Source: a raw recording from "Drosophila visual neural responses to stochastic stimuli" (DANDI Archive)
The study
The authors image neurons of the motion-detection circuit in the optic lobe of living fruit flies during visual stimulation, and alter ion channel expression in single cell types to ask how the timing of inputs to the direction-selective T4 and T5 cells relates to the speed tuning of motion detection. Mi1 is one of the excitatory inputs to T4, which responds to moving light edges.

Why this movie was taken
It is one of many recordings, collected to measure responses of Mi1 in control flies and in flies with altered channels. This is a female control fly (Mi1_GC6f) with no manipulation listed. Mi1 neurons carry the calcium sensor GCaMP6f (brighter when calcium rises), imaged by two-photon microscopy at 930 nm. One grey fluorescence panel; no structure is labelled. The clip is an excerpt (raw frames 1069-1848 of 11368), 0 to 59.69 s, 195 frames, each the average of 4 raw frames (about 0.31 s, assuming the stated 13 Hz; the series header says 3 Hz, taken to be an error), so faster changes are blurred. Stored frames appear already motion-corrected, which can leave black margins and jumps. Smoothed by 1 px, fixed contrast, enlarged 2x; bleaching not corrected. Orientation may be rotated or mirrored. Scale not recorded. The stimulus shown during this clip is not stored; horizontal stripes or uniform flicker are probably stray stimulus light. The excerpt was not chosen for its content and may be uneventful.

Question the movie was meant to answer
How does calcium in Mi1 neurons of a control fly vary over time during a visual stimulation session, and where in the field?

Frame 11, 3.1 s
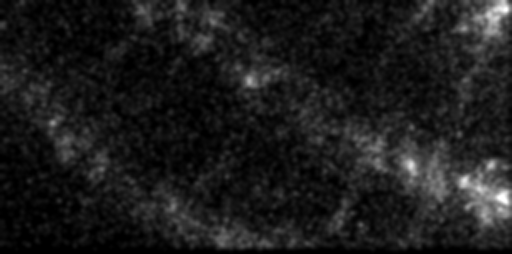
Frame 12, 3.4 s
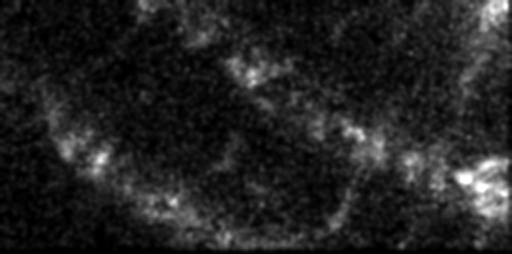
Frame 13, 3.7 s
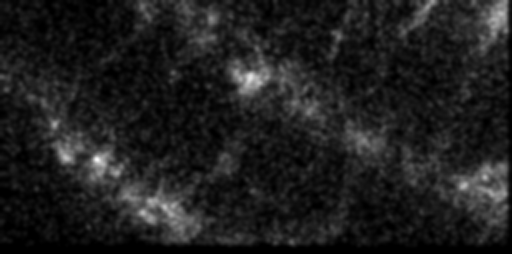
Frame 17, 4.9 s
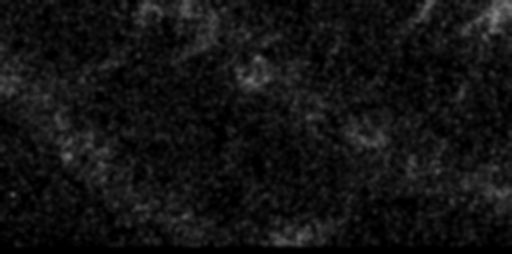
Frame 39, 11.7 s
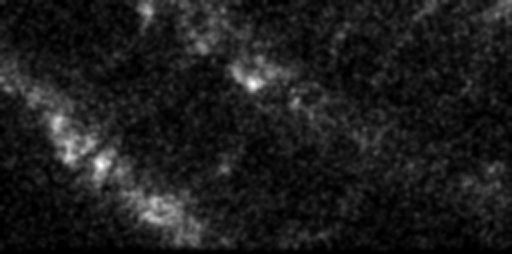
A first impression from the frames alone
Activity crosses the Mi1 columns in opposite orders in two episodes before any visible stimulus light. Near 3 s the end group peaks first (3.4 s) and the middle clump and far lower stretch follow (3.7-4.3 s). Near 12 s the lower stretch and middle clump lead (11.7-12.0 s) and the end group follows at 12.9 s. Mi1 maps visual space column by column, so a dim pattern moving both ways could produce this. If the screen was dark, it would be internally driven activity crossing columns, which the background does not predict. Opposite changes in neighbouring regions within one step argue against simple defocus, but a tilt could contribute. Only two episodes were seen.

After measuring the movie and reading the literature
Activity sweeps the fly's visual map both ways
Twice before the bright stimulus began in one fly, calcium activity crossed a row of visual neurons, first one way and then the other, most likely because something moved across the screen in different directions, although the record does not say what was shown.

The test that would settle the cause, the stimulus log, is missing, so only the pattern is shown here; what drove it is inferred.

Mi1 neurons tile the medulla so that neighbouring cells look at neighbouring points in space. Something bright crossing the eye should light them up in turn. In 2 of 2 episodes before the light step, in one fly, that is roughly what is seen. In the first, the right of the upper band leads: half-rise 2.90, 3.17 and 3.53 s at x = 410, 358 and 300. In the second the order is reversed: 12.88, 12.07 and 11.72 s. Of region pairs separable in both episodes, 11 of 12 reverse in the upper band and 11 of 11 in the lower. Parts joined by visible fibres have zero lag, probably two layers of the same columns (inference).

The sweep is not perfectly smooth. Neighbours swap order in places, five lower-left regions rise together within sampling, and lower-band order leans on its two ends. Added noise widens the lower-band correlation to include zero. Order between groups is firm; order within them is not. Image shifts are small. Averaging four raw frames hides lags below 0.3 s but cannot reverse lags of 0.6-1.2 s.

Was the screen dark? The evidence is mixed. The lower-left corner glows faintly before one response and after the other, with a flat spatial profile like screen light. But the glow is gone when the right end responds in frames 43-44, the top-left corner does not share it, and the stripes of known stray light are absent. I give screen light about even odds and do not rest the case on it. 'Before any visible stimulus light' is fair for the stripes; 'dark' is unproven.

What favours a stimulus is the form: events of about 2 s, 8-9 s apart, crossing in different orders, then a new stimulus. The nearest paper opened, PMC13211874, shows local Mi1 receptive fields and opens its T4/T5 sessions with edges in four directions. It is another study, and the passages read do not show order across columns. The source paper could not be opened. None of five other movies has a quiet baseline, so repetition is untested.

Verdict: a real two-way order across Mi1 columns, most likely (83%) ordinary retinotopic responses to an unrecorded moving stimulus. Successive patches (9%) and a spontaneous wave (6%) remain open.

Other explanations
1. Internally driven activity crossing columns in darkness: about 6%. For: no stripes in the episodes and the corner glow does not accompany the right-side responses. Against: about 2 s events in both layers, in different orders, just before a stimulus starts. Not excluded without the log.
2. A stimulus that is not a moving edge or bar, such as patches at successive places: about 9%. At 0.31 s a frame, near-simultaneous rises within the lower-left group make this a real rival; graded upper-band latencies mildly oppose it.
3. Tilt, defocus or motion: about 2%. Shifts are small and the rises are local and large.
4. For the corner glow only: scattered or out-of-focus fluorescence rather than screen light, about 50%. This would remove that support but not the sweep.

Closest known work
Nearest opened: PMC13211874 (passages). Same: Mi1, GCaMP6f, two-photon; ON responses, local spatiotemporal receptive fields mapped with bars, retinotopic inputs to the medulla. Its T4/T5 sessions always began with ON and OFF edges moving in four directions at 20 deg/s. Different: that edge set was for T4/T5, and the passages read show no order of activity across Mi1 columns. Left as new: only this example of the order, in one fly with an unrecorded stimulus.
PMC10673857 (opened at passages): Mi1 responses to expanding discs; no two-way sweep in passages read.
PMC5737883 (opened at passages): Mi1 and Tm3 as T4 inputs; no population sweep.
PMC11450186 (opened at passages): nothing relevant in passages returned.
PMC7485980 (opened at passages): no spontaneous Mi1 wave in passages read.
PMC3812233 (not opened; listing): propagating spontaneous activity in adult mouse retina lacking inhibition; other animal and cause.

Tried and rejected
- Shared row-stripe covariance as a light detector: works after the step, null in the episodes, too insensitive for light a quarter as strong.
- Dark-tile averages: follow nearby tissue.
- Combined five-patch index: contaminated by tissue; patches disagree.
- Distance profile of the glow: flat before and after the response, falling at its peak, absent during the right-side response; gives both for and against.
- Lag scan in all movies: missed episode 1.
- Registration as a cause: rejected.
- Averaging: each frame is the mean of 4 raw frames, so lags under about 0.3 s are unresolved. Averaging and 1 px smoothing cannot reverse the order of groups 0.6-1.2 s apart. Line-scan time within a raw frame is under 0.08 s, too short. Excerpting matters: the clip starts shortly before episode 1, so earlier episodes, perhaps in more directions, are unseen, and '2 of 2' is only this minute.

